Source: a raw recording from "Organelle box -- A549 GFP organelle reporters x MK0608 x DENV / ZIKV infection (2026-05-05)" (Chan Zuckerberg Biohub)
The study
Live human A549 lung adenocarcinoma cells carry one GFP organelle marker and one mCherry virus reporter. Wells combine the antiviral MK-0608 (blocks viral genome replication) or its solvent DMSO with no infection, dengue (DENV) or Zika virus (ZIKV), and are imaged in 3D on a spinning-disk confocal.

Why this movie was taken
It is one of 16 fields of the uninfected, DMSO control well for this marker; the other well filmed with it is uninfected with 30 µM MK-0608. Nobody chose it for an event. Top left: GFP-TOMM20 (mitochondrial outer membrane), maximum projection that may miss part of the cell depth. Top right: label-free phase, one plane. Bottom left: mCherry pAL40, a DENV infection sensor; from general knowledge, such sensors sit in the endoplasmic reticulum and enter the nucleus once cut by the viral protease. Bottom right: merge, GFP green, mCherry magenta. Four frames, at 0, 6, 12 and 18 h; 0.353 µm per pixel. Fluorescence is shown at gamma 0.7 with fixed contrast and can saturate; bleaching, drift and focus are uncorrected. Cells can move, divide or detach unseen between frames.

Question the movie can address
In uninfected, vehicle-treated cells, what do the mitochondria, the sensor's distribution and the cell layer look like over 18 h, and does anything change?

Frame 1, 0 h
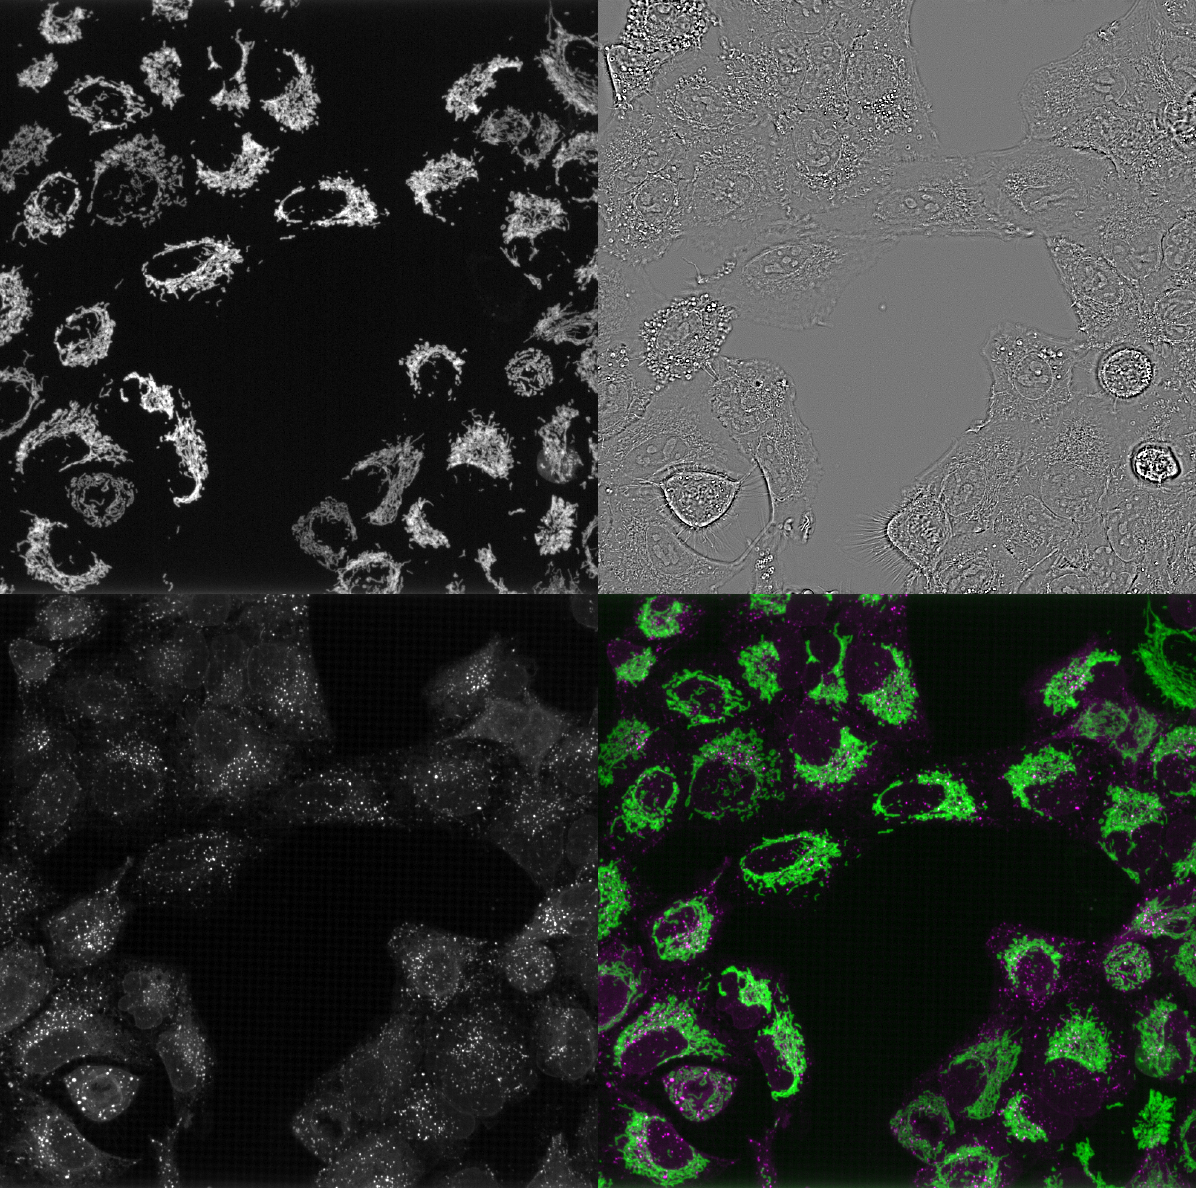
These A549 cells form a loose epithelial sheet around open substrate, their thin lamellae spreading to the gap's edges and a narrow bridge of cells crossing it. Mitochondria supply ATP and metabolic intermediates, and carry antiviral signalling through MAVS on the same outer membrane that GFP-TOMM20, a protein-import receptor, labels. In other work, flaviviruses remodel mitochondria and the ER, so this uninfected, vehicle-treated well shows what the cells do without virus or drug.

Most cells hold tubular mitochondria packed into perinuclear rings or one-sided crescents, with few reaching the thin periphery. Such clustering is usual where microtubules focus near the nucleus. TOMM20 brightness differs between neighbours, probably from uneven reporter expression. A flat cell at the gap's right edge has almost no signal from either reporter.

The sensor lies in cytoplasmic puncta over a diffuse haze and faintly outlines many nuclei, without filling them. A nuclear rim fits an ER-anchored sensor that no viral protease has cut, as in a similar published reporter (PMC9640912). The puncta are not an obvious ER network; they may be aggregates or lysosomal material.

Some cells appear to be dividing. Two partly rounded cells trailing retraction fibres exclude the sensor from irregular bodies in the nuclear region, inside a ring of mitochondria; these are probably condensed chromosomes in early mitosis. Two more cells are fully round. The larger has short mitochondria throughout its body, compatible with mitosis or loosened adhesion; the smaller, highly refractile one adds a diffuse TOMM20 glow over a neighbour's tubular network, so it may be dying on top of the sheet.

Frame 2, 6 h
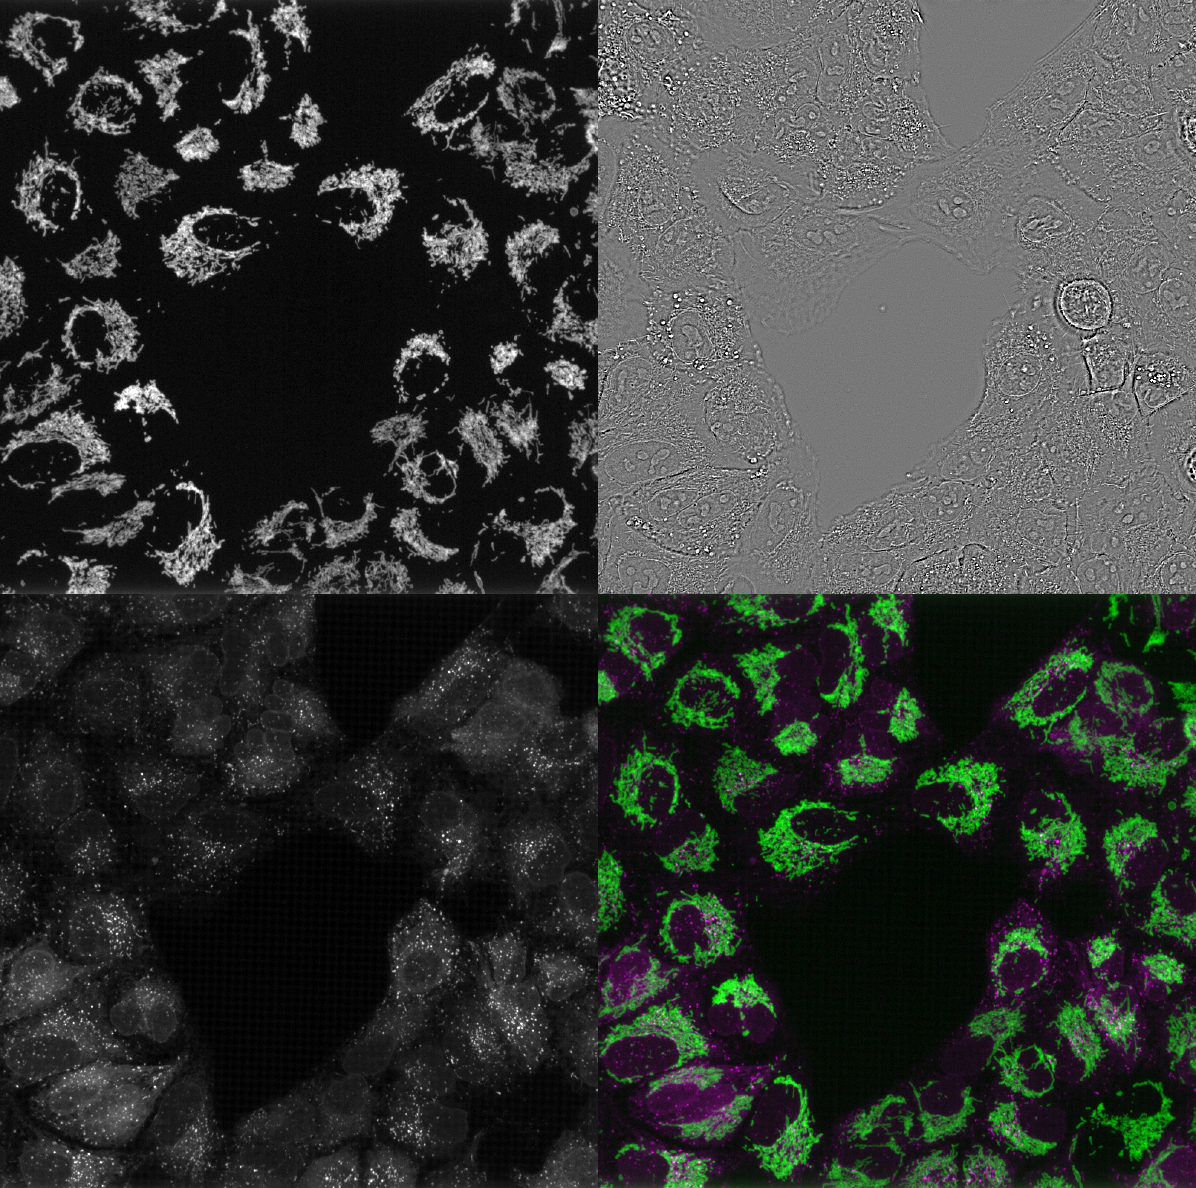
The sheet is closing its gap and filling in. Cells have advanced across the lower end and narrowed the upper opening, and the bridge is broader; the open central area has fallen from at least 6,000 to about 4,600 µm², probably through lamellipodial crawling plus new cells from division. Where each partly rounded, apparently mitotic cell stood at 0 h, two adjacent nuclei with nucleoli now lie in flat cytoplasm beside two separate mitochondrial clusters, which supports division between frames. The larger round cell also appears to have divided: near its former place sit two small, angular cells, each with a compact mitochondrial cluster.

The flat cell with almost no reporter signal at the gap's right edge is no longer there, and a round cell lacking both reporters stands at its site. It is probably the same cell, rounded for mitosis or losing adhesion, so its darkness reflects lack of expression rather than depth. A similar refractile, TOMM20-glowing body lies at the field's edge beside the smaller round cell's old position, so that cell may simply have shifted.

The granule-rich cell at the gap's left side has flattened. Mitochondria stay tubular and mostly perinuclear; clusters have moved and reshaped with their cells, without widespread fragmentation.

The sensor keeps its puncta, haze and nuclear outlines, and no nucleus clearly exceeds its cytoplasm. The brightest puncta have dimmed modestly while the haze has risen slightly, so simple bleaching or focus loss does not explain it well; material leaving the puncta or a thicker cell layer could.

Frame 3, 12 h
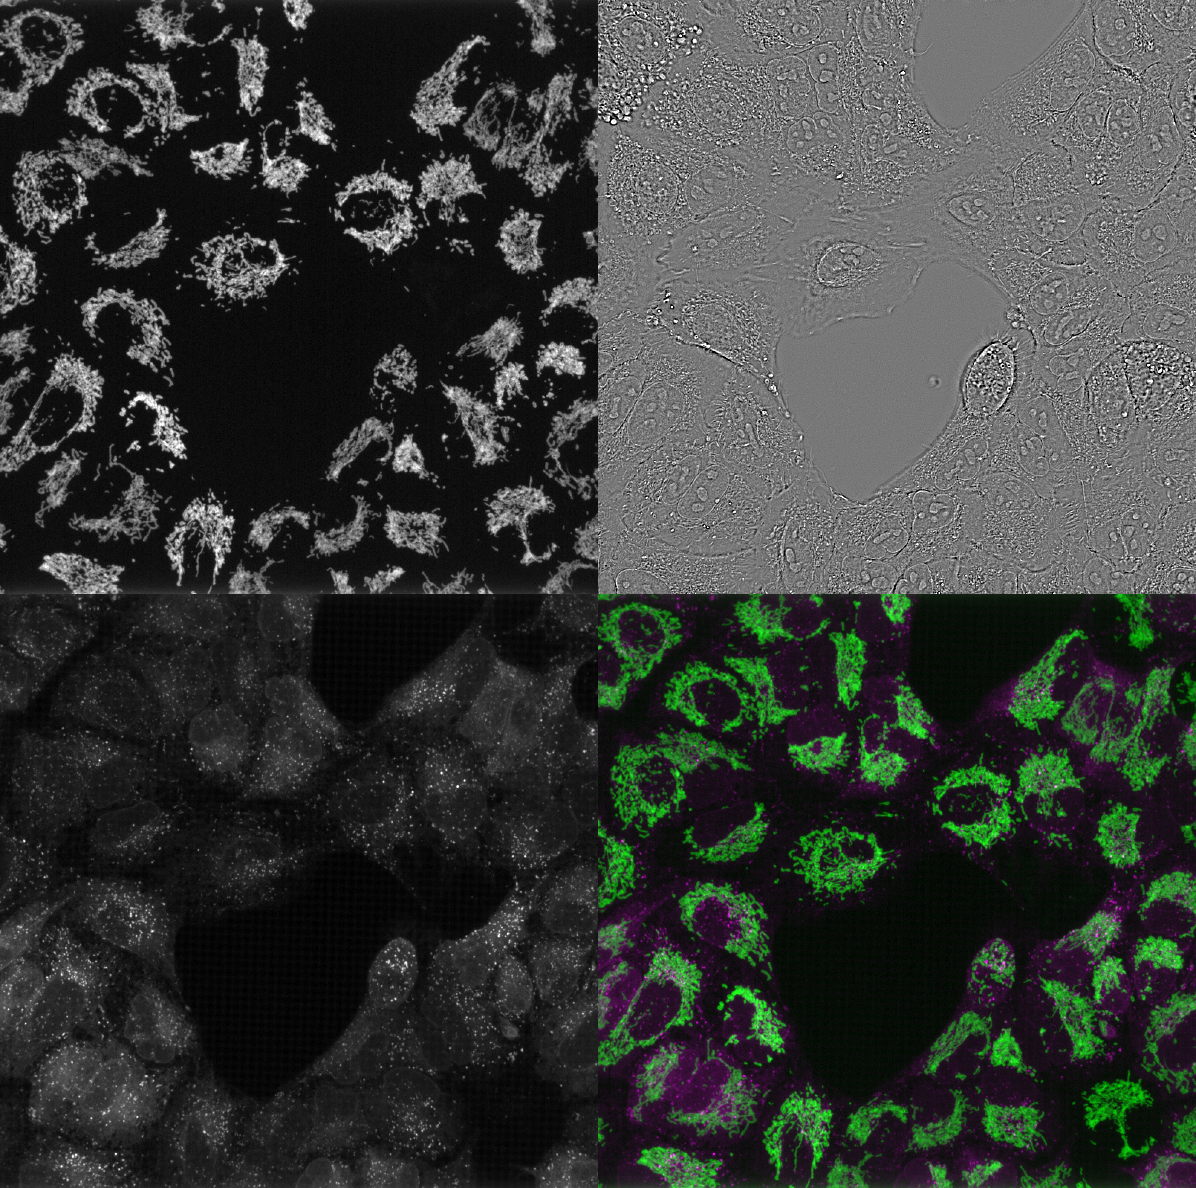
The sheet keeps closing while it rearranges. The bridge cells have shifted and thickened the crossing, the gap's lower tip has drawn in, and the open central area has fallen by about 30%, from 4,600 to 3,200 µm². Both main bridge cells have spread their mitochondria from one-sided masses into more even rings around the nucleus, probably as motors and the cytoskeleton repositioned them during migration; many now look like shorter rods than the threads of 0 and 6 h.

The reporter-negative round cell is gone, and flat cytoplasm lacking both reporters, with two neighbouring nuclei, now covers its site and reaches the gap's edge. One such nucleus lay here at 0 h, so division followed by respreading is likely. The small probable daughters nearby have not fully spread: they remain raised and granular, although their mitochondrial clusters have loosened.

At the gap's right edge, a formerly spread cell has apparently retracted into a granular oval, its mitochondrial ring now a smaller patch of short pieces. Mitotic entry, lost adhesion or stress could explain this.

Elsewhere mitochondria remain largely tubular. The sensor stays punctate and diffuse without clear nuclear enrichment, its brightest puncta dimming further as the haze rises again.

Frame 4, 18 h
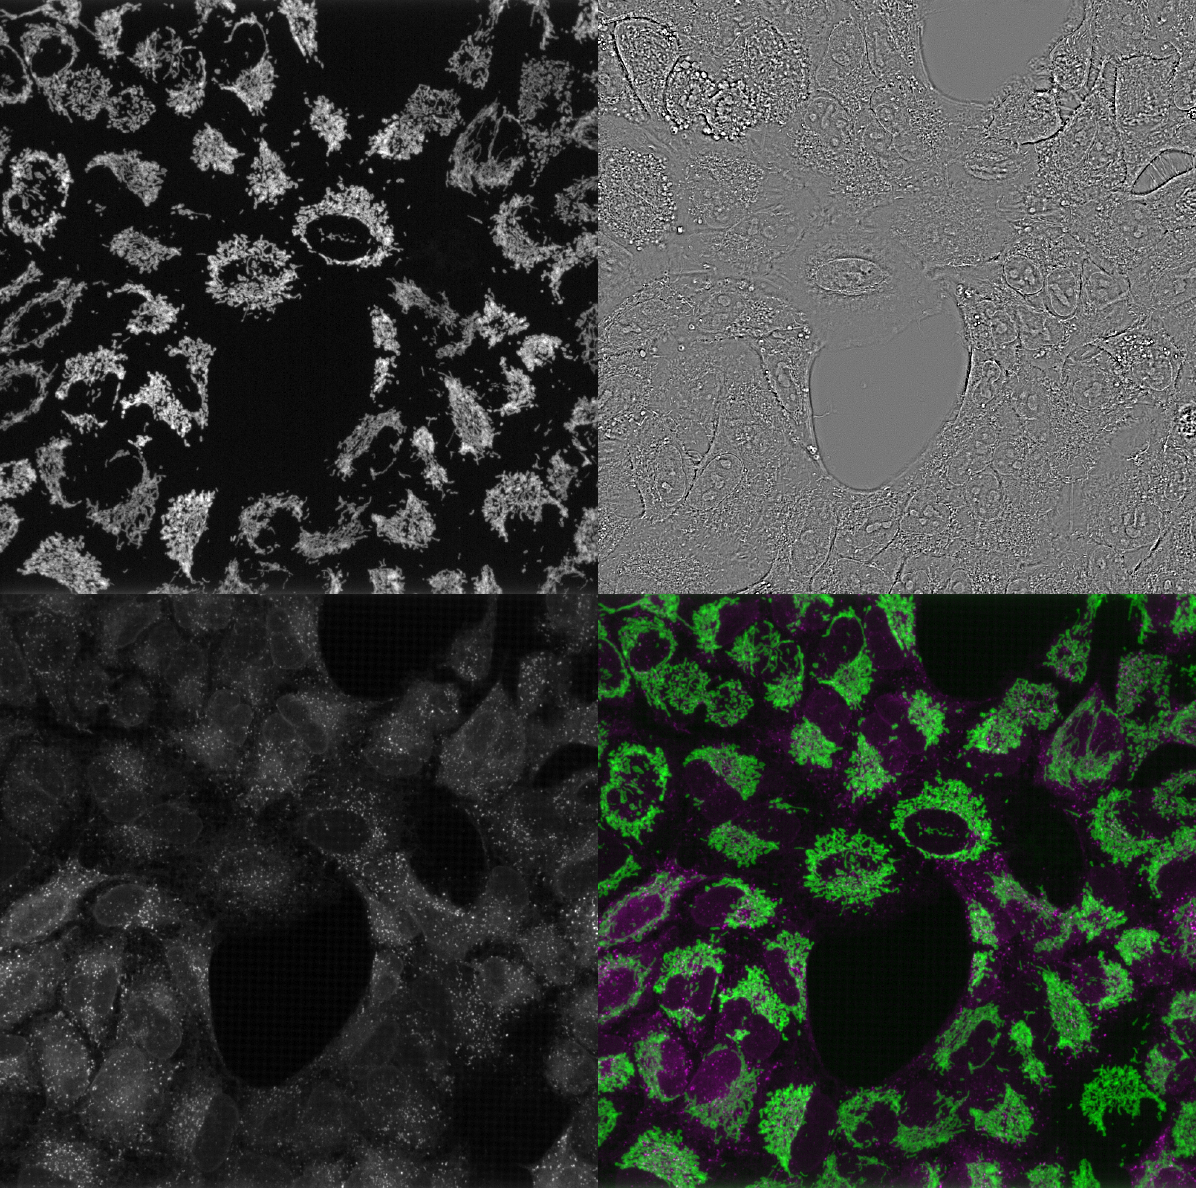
The sheet continues to close: cells have drawn in around the central gap, leaving it smoother-edged and about a third smaller, at roughly 2,100 µm², and the visible part of the upper gap is smaller too. Crawling and crowding probably both contribute; a contractile actin cable could smooth the margin, but actin is unlabelled. The two main bridge cells have come closer together, each keeping a mitochondrial ring around its nucleus. The advance is not uniform. Beside the upper gap several cells have pulled in, and narrow clefts crossed by fine fibres have opened between neighbours, so local retraction goes on within the closing layer.

The granular oval at the right edge is gone. Two small mitochondrial clusters now lie end to end along that margin, in two adjoining cells, each with its own nucleus, the lower one lobed. Daughters of an unseen division are therefore more likely than one respread cell with a split network, though a neighbour could have moved in. This favours reversible rounding over death.

Mitochondria in the bridge cells remain short rods, much as at 12 h, and the field shows no clear further shortening, so there is no sign of widespread fission in this interval.

Sensor puncta persist but are dimmer again, over a slightly stronger haze. In a bright left-hand cell the nucleus carries haze but is ringed by brighter cytoplasm, so it shows no accumulation; without virus, the nuclear signal is probably uncut background or overlying cytoplasm.

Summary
These A549 cells behave as a migrating, probably dividing epithelial sheet. Lamellae crawl over open substrate while mitochondria move and reshape with each cell's nucleus and cytoskeleton. At 0 h the sheet surrounds a wide gap crossed by a narrow cell bridge, tubular mitochondria form perinuclear rings or crescents, and two partly rounded cells show sensor-excluding bodies that are probably condensed chromosomes. By 6 h paired nuclei stand at both sites, two small cells lie near a former round cell's place, and a reporter-negative cell has rounded up. By 12 h two reporter-negative nuclei lie in flat cytoplasm there, the bridge cells have spread their mitochondria into more even rings, and a cell at the gap's right edge has drawn into a granular oval. By 18 h two flat cells lie along that margin. The central gap shrinks at every step, from at least 6,000 to about 4,600, 3,200 and 2,100 µm², and remains open, while new clefts appear beside the upper gap at 18 h. Much of the rounding therefore looks mitotic and reversible, but identities and divisions between frames are inferred. The sensor remains mainly cytoplasmic, as puncta over haze with faint nuclear outlines.

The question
The movie answers partly. Uninfected, vehicle-treated cells keep extensive, mostly tubular perinuclear mitochondria throughout. The bridge cells' mitochondria look shorter from 12 h, but the field as a whole shows no clear shortening. The sensor shows no convincing nuclear accumulation in any frame. Its brightest puncta dim steadily, by roughly 40% over 18 h, while the diffuse haze rises by about 30%; both trends recur in three other fields of this well and two of the MK-0608 well. Simple bleaching or defocus would not be expected to raise the haze, so redistribution, or a denser layer combined with bleaching, remains possible. The cell layer changes most clearly, filling its main gaps with local rounding, retraction and respreading. Four frames of one field cannot give division or death rates, well-to-well variation, or any effect of MK-0608, DMSO or virus.

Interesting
First, the sensor shifts from bright puncta toward haze without virus or nuclear entry. Turnover of aggregates or lysosomal material could do this, so infected wells need time-matched uninfected controls when diffuse sensor signal is scored. Confidence is high for the trend and low for its cause; LysoTracker, an ER marker, and fields imaged only at 18 h would test it.

Second, reporter expression is patchy. One cell at the gap's right edge lacks almost all signal from both reporters at 0 h, and two nuclei share that state at 12 and 18 h, as if inherited through division. Other cells, at the upper right and lower right, have bright TOMM20 but little or no sensor, so the two constructs can be lost or silenced separately. Such cells could hide infection from the sensor. Confidence is high for absent signal and low for cause; nuclear and membrane dyes, or sorting and genotyping, would help.

Third, cells at the upper left are packed with refractile granules in every frame. These could be lipid droplets, lamellar bodies (A549 cells resemble type II alveolar cells) or stress vacuoles. Confidence in their identity is low; BODIPY, LysoTracker and ABCA3 staining would distinguish them.

